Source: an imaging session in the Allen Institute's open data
# In a moving mouse, inhibitory neurons keep changing while the picture stands still

A mouse looks at motionless stripes. Nothing happens on the screen for ten seconds, and one might expect its visual cortex to settle down. As long as the animal was moving, the inhibitory neurons recorded here did not. A new grating set off a brief burst, which gave way to a low point about three seconds later. From there about half of the cells climbed for ten seconds or more, while a small group faded. Meanwhile the population's pattern grew more distinct, until two gratings of the same orientation drove very different sets of cells.

The mouse supplied a control of its own. It caught nearly every change for 19 minutes and then quit, while the gratings went on changing for another 41. The burst, the climb and the selectivity all outlasted its interest.

## The cells and the task

Inhibitory neurons in the cortex come in several families, known from other work. Parvalbumin (PV) cells respond quickly and restrain the output of nearby excitatory cells. Somatostatin (SST) cells inhibit dendrites and other interneurons. VIP cells mainly inhibit SST cells, and so can release the circuit from inhibition. Neurogliaform cells, common in layer 1, supply slow, diffuse inhibition. In this mouse, a 109-day-old female, the calcium indicator jGCaMP8s was targeted to all inhibitory neurons. The families cannot be told apart here, so every assignment of a cell type below is a guess.

The recording covered a patch of primary visual cortex 400 µm wide, at eight depths from 40 to 320 µm, about 9.5 times a second. That runs from layer 1 to roughly the bottom of layer 2/3. It yielded about 450 cells, leaving out dim cells, cells at the unstable edge of the field and possible duplicates between depths. Activity is given as percent fluorescence above each cell's baseline, and changes in it as percentage points. Uncertainties and shaded bands are standard errors across trials.

The mouse was at an early stage of change-detection training, head-fixed on a running disc. In the standard protocol for this stage, a static grating stays on the screen until it is replaced, with no blank, by one at right angles. A lick within a second earned water. There were 318 changes, a median of 9 seconds apart, and 37 sham changes at which the picture stayed the same.

While working, the mouse caught 77 of 80 changes, with a median delay of 0.6 seconds, and licked at 2 of 14 shams. It also licked too early on 60% of trials, which postponed the change. After about 0.8 ml of water it stopped, from one trial to the next. It caught 5 of the remaining 215 changes and licked promptly at only 2 of 18 free drops, which suggests it had drunk enough. Its 210 late misses show the circuit responding to vision without reward.

## A change excites for a moment, then clears what had built up

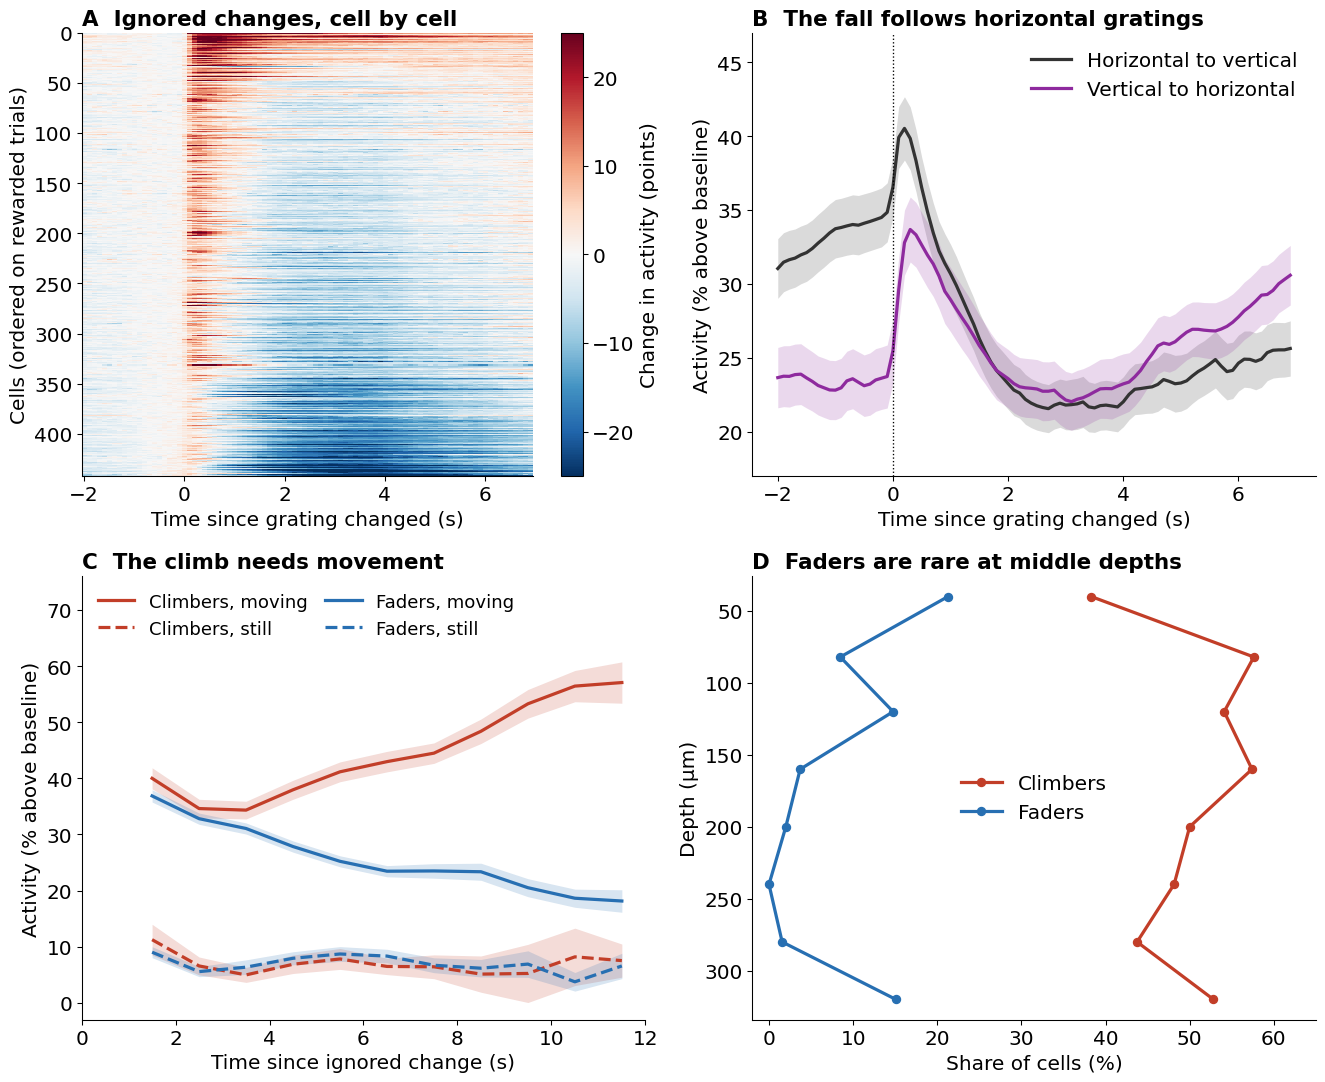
In the first 0.4 seconds after a change, 344 cells (76%) were excited, or 60% with a harsher correction for the glow of the surrounding tissue. The population rose by about 7 points and peaked at a quarter of a second. Sham changes did nothing. Only 18 cells were suppressed straight away, and their suppression showed only once that glow was subtracted.

Then, on average, the sign reversed (panel A). Two to four seconds after an ignored change, 308 cells (68%) were below their earlier level, and only 36 were above it. Average activity fell from 29% to 23%, with the trough at about 3 seconds. Nearly half of all cells, 213, were first excited and then suppressed.

That average hides two different events (panel B). When a horizontal grating gave way to a vertical one, activity fell from 34% to 22%, and about 80% of cells took part. In the other direction it was 24% both before and after, with a quarter of the cells falling and a quarter rising. The population reached much the same low point from very different starting levels.

The fall was not caused by the mouse slowing down. It averaged 6.4 points on 62 trials with continuous movement and 6.6 points on 35 trials with almost none, although it disappeared after longer rest. No fall followed the 23 sham changes in the same period. It was also present in the cells' uncorrected fluorescence.

The burst is probably the arrival of excitation from the thalamus and local excitatory cells. The fall could be inhibition from the few interneurons that stay active. More likely it is the loss of a drive that the previous grating had built up, because the cells that rose most between changes fell furthest after them (r = 0.89).

## Half the cells climb while the mouse moves

Between 3 and 12 seconds after an ignored change, 217 cells (48%) rose and 39 (9%) declined, after allowing for movement. Call them climbers and faders, although they are the two ends of a continuum. No cell qualified as either when the activity was shifted in time against the gratings. Together the cells carried a rough measure of the picture's age. On held-out trials their pattern gave the time since the last change with a median error of 1.4 seconds, against 2.1 seconds for the best fixed guess.

Cells picked as climbers during the working period went on climbing after the mouse quit, but only while it moved (panel C). In the moving mouse they rose from 34% at 2–4 seconds to 57% at 10–12 seconds, and faders fell from 32% to 18%. Neither speed nor time spent running explained these trends. In the still mouse both groups stayed near 5–10%, and no cell climbed reliably.

A ramp before a rewarded event looks like anticipation, and VIP cells do ramp in the blanks between familiar images later in this kind of training (Garrett et al., 2020, eLife). Two observations argue against anticipation of reward here. First, each cell's slope was closely preserved after the mouse stopped working (r = 0.84). Slopes were about 1.5 times steeper during work, but that difference vanished when only periods of movement were compared. Second, the climb depended partly on the picture, although every grating predicted reward equally. Some cells rose steeply under one grating and stayed flat under another.

Slow adaptation, expressed when the cortex is aroused, is the likelier mechanism. During ten seconds of a drifting grating, PV and VIP cells are known to grow more active while most SST cells decline (Heintz et al., 2022, Nature Communications). Ramps also appear in the visual cortex of naive, passive mice, where they resemble relaxation from the last stimulus (Huang et al., 2026, Science Advances). A plausible guess is that the faders inhibit the climbers and release them as they tire. This recording cannot show that connection.

## Bursts are briefest at middle depths, and faders lie above and below

Each cell's burst had a characteristic speed. Among the 189 most reliably excited cells, the time to reach half of the peak ranged from about 30 to 145 milliseconds (10th to 90th percentile). Cells kept their places in that order across separate sets of trials (rank correlation 0.83). These times are finer than one imaging frame because changes fell at varying moments within the frame. The earliest are too short for vision, probably through a small clock offset, so only the differences should be trusted.

Cells between 160 and 280 µm were quickest, with a median of 55 milliseconds. The 15 reliable cells at 40 µm, in layer 1, took 125 milliseconds, and the deepest cells, at 320 µm, took about 100. Yet all depths began to rise within about 25 milliseconds of one another. The top and bottom cells were slow mainly because they kept rising, to a higher peak.

Faders followed the same layout (panel D of the first figure). They made up about 15% of the cells at 40–120 µm and at 320 µm, but only 2% in between. Climbers were about half of the cells at every depth except layer 1, where they were somewhat fewer. Faders gave the large, slow bursts: about 20 points against 4 in climbers, reaching half height at 125 milliseconds against about 70.

The fast cells of the middle depths may be PV cells. The upper faders could be neurogliaform or other layer 1 cells, and the deep ones SST cells. Their late peaks probably reflect longer firing or slower calcium, rather than a later place in a chain of synapses.

## Two gratings of one orientation drive different cells

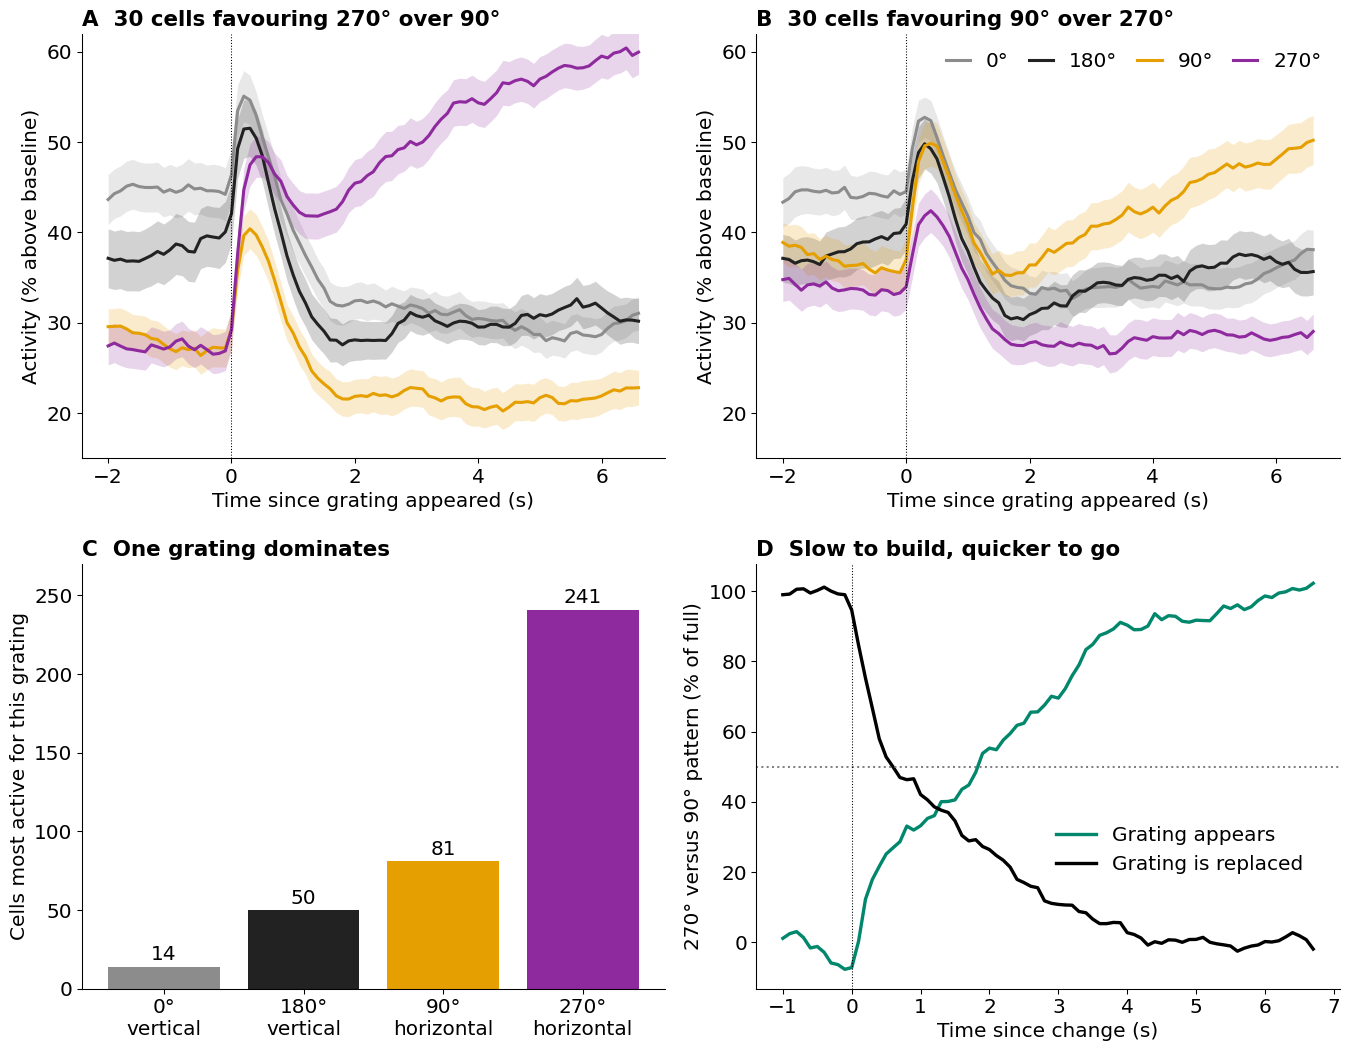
The task used four gratings, which form two pairs of twins: nominally vertical at 0° and 180°, and horizontal at 90° and 270°. Turning a static grating through half a circle keeps its orientation and can only shift where its light and dark bars fall. Cells that cared only about orientation would treat twins alike.

These cells did not. Four to seven seconds after a change, 386 cells (86%) distinguished among the gratings, and 241 of them were most active under the 270° grating. Its twin was the favourite of 81, and the two vertical gratings of 50 and 14 (panel C). Average activity was 32% under the favoured grating and 24–25% under the others, at similar running speeds. The bias held both during work and after it, although the 90° grating caught up in waits longer than ten seconds.

The patterns evoked by the two horizontal twins lay further apart than the 90° pattern lay from either vertical one. Cells with a strong preference for one horizontal twin were least active under the other, with the vertical gratings in between (panels A and B, shown on trials not used to choose the cells). Cells favouring opposite twins rule out a mere change in overall arousal.

The difference was present from the start and grew with viewing time. In the first half second 46 cells distinguished the horizontal twins, and at six seconds 235 did. The pattern needed 1.9 seconds to reach half strength and about 4 seconds to reach 90%. When the grating was replaced, it halved in 0.6 seconds and was nearly gone after 3 (panel D). A rise slower than the fall suggests some real growth in firing, but lingering calcium exaggerates it. If calcium takes half a second to a second to decay, firing carried about half or more of the final difference from the outset.

A horizontal grating did leave a trace. Six seconds into a vertical grating, the population still revealed which horizontal twin had preceded it on 86% of held-out trials. Chance was 50%, and the best of 100 shuffles reached 62%. The vertical twins left no reliable trace. The horizontal trace did not resemble the pattern evoked by the grating itself (r = −0.02). It may be an after-effect of adaptation, and nothing suggests that the mouse used it.

The likeliest explanation for the twins is local brightness. This patch of cortex sees a small part of the screen, which may lie under a light bar in one twin and a dark bar in the other. Mouse visual cortex contains domains dominated by responses to light or to dark (Tring et al., 2022, Nature Communications), and interneurons that pool their neighbours would inherit such a bias. The vertical twins differed less than half as much, perhaps because sideways eye movements blur the position of vertical bars. Neither gaze nor receptive fields were available to test this. The winning grating is probably an accident of where this patch looks.

## Quitting leaves the burst intact

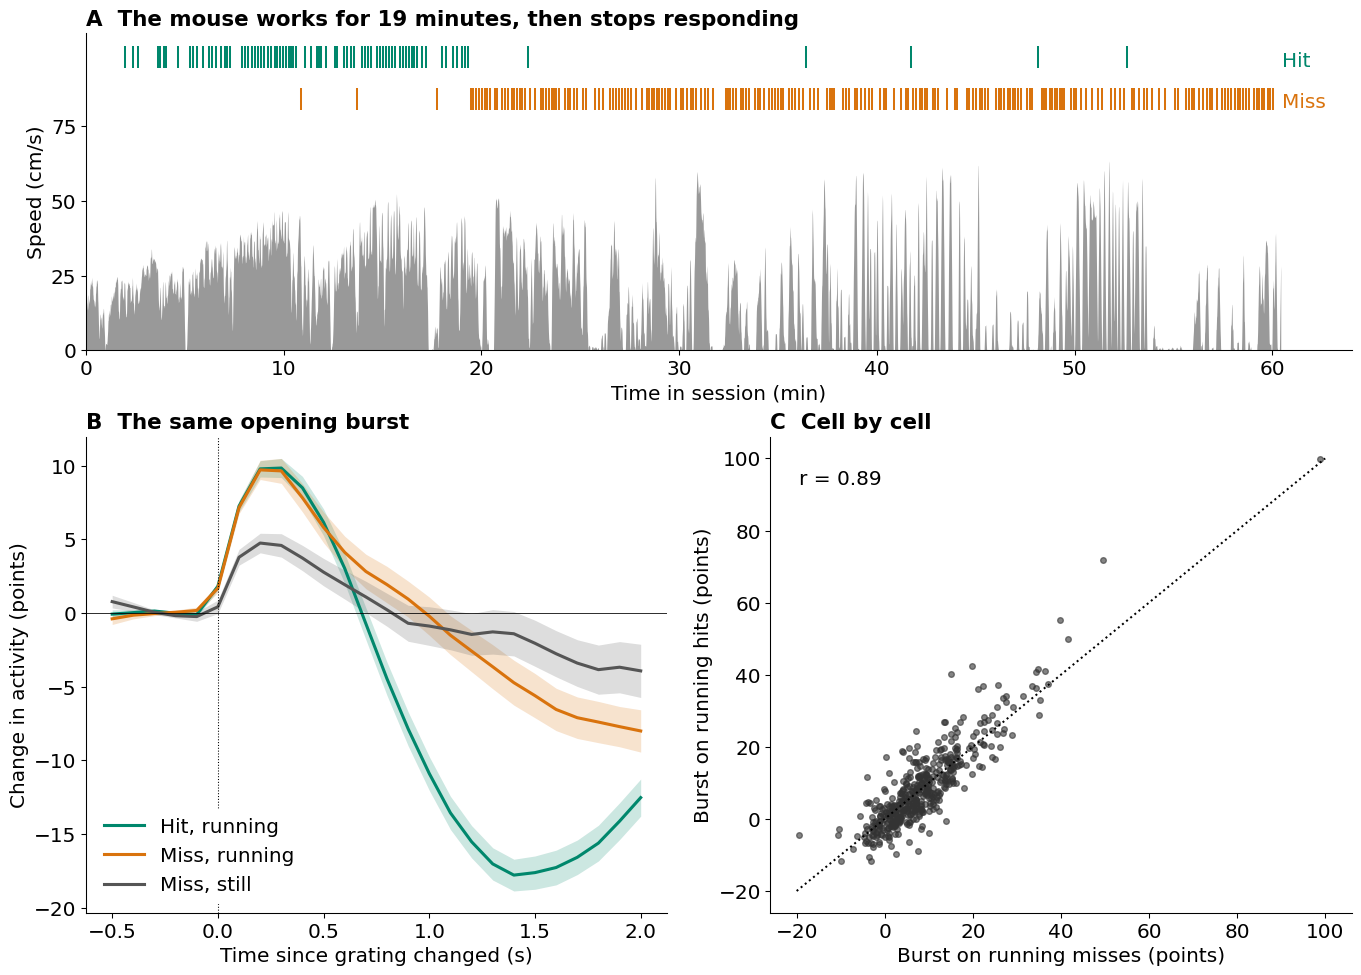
The mouse's hit rate fell from 96% to 2% (panel A), yet its inhibitory neurons kept registering the changes. Between 0.1 and 0.4 seconds, the burst averaged 8.8 ± 0.6 points on 73 running hits and 8.6 ± 0.7 points on 55 misses at nearly the same speed (panel B). Largely the same cells produced it (r = 0.89, panel C). Even on misses, the first half second of activity identified which horizontal twin had appeared on 96% of trials.

Movement mattered much more. When the mouse sat still, the burst halved, to 4.2 ± 0.7 points. Because the mouse ran 85% of the time while working and 45% afterwards, a plain comparison of hits and misses would mistake an effect of running for one of attention. Nor did the burst wear out over the hour. In the moving mouse it measured 8.6, 8.4 and 9.3 points in successive thirds of the session.

Some things did differ. A few dozen cells responded more on hits, and a few dozen less. In the moving mouse, climbers reached 39% at 10–12 seconds during work and 57% afterwards. Hits came early and misses late, however, so those differences could reflect elapsed time or slow drift of the tissue. The decision to stop responding was probably made downstream of this circuit, though the excitatory cells here were not observed.

## Almost every cell follows movement

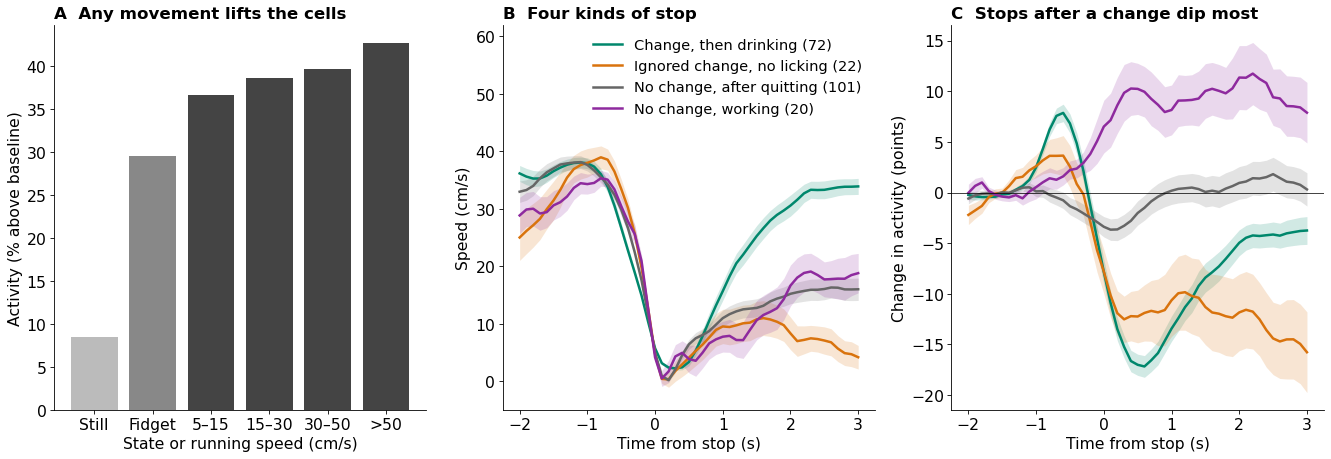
After quitting, the mouse alternated between rest and bouts of running. Movement raised the activity of 429 cells (95%) and lowered that of just one. A harsher correction for background glow changed those counts to 400 and 11.

The effect was closer to a switch than to a speedometer (panel A). Activity averaged 9% at rest and 30% during fidgets that hardly turned the disc. It reached 37% at 5–15 cm/s and only 43% above 50 cm/s. About a fifth of the rise was complete 0.2 seconds before the disc began to move. The full swing, about 30 points, was four times the average visual burst.

This points to a shared arousal or motor signal, possibly carried by acetylcholine. Running is known to activate PV, SST and VIP cells together when there is something to see (Pakan et al., 2016, eLife). Inhibitory subtypes also differ in their dependence on state, and some are more active at rest (Bugeon et al., 2022, Nature). Such cells were strikingly scarce here, perhaps because a grating was always on the screen.

## The pause to drink brings a deep, brief dip

On a hit, the mouse braked from 36 cm/s almost to a halt, drank, and was running again within about three seconds. During that pause 383 cells (85%) lost activity. The population fell from 34% to 18%, with its low point 1.4 seconds after the change, and it fell on 72 of 77 hits. Fewer cells were suppressed in layer 1, 62% against 77–94% elsewhere, probably because their long visual bursts masked the dip. Measured against running misses, layer 1 fell as far as any depth.

Neither stopping nor the new picture produced such a dip alone (panels B and C above). Stops to drink lowered activity by 16 ± 1 points. Equally sharp stops with no change and no licking lowered it by 2 after the mouse had quit, and raised it by 9 during work, when the disc often rolled backwards. Running misses showed a fall of only 4 points at the same delay, and unrewarded bouts of licking gave 2 or 3.

Together, though, a change and a stop reproduced much of the dip without any water. On 22 occasions the mouse halted just after an ignored change, and activity fell by 12 ± 3 points, not reliably less than when it drank. Drinking may deepen the dip, but this session does not establish that.

The cells most sensitive to movement dipped most (rank correlation 0.52). One guess is that a hit withdraws two drives at once, that of the old grating and that of movement. The brain also shifts slightly during braking. A shift in focus should brighten some cells and dim others, unlike this general dimming at all eight depths, but it may contribute.

Reward activates most VIP cells across the cortex during early learning of an auditory task (Szadai et al., 2022, eLife), so some excitation might have been expected. Here only 18 cells were above their earlier level while the mouse drank. As a group they were just as raised after ignored changes, so they were probably answering the grating. Any reward excitation was rare, brief or hidden beneath the fall.

## What this session suggests

In this one mouse, inhibitory activity depended on whether the animal was moving, which bars were on the screen and how long they had been there. The opening burst and the identity of the climbing cells depended surprisingly little on whether the animal meant to respond. If these calcium signals translate into inhibition delivered, a stable scene gradually recruits its own pattern of inhibition in an active animal, and a change largely clears it. That could help the cortex discount what has stayed the same and respond to what is new. Whether it does so is a question for a recording that includes the excitatory cells.

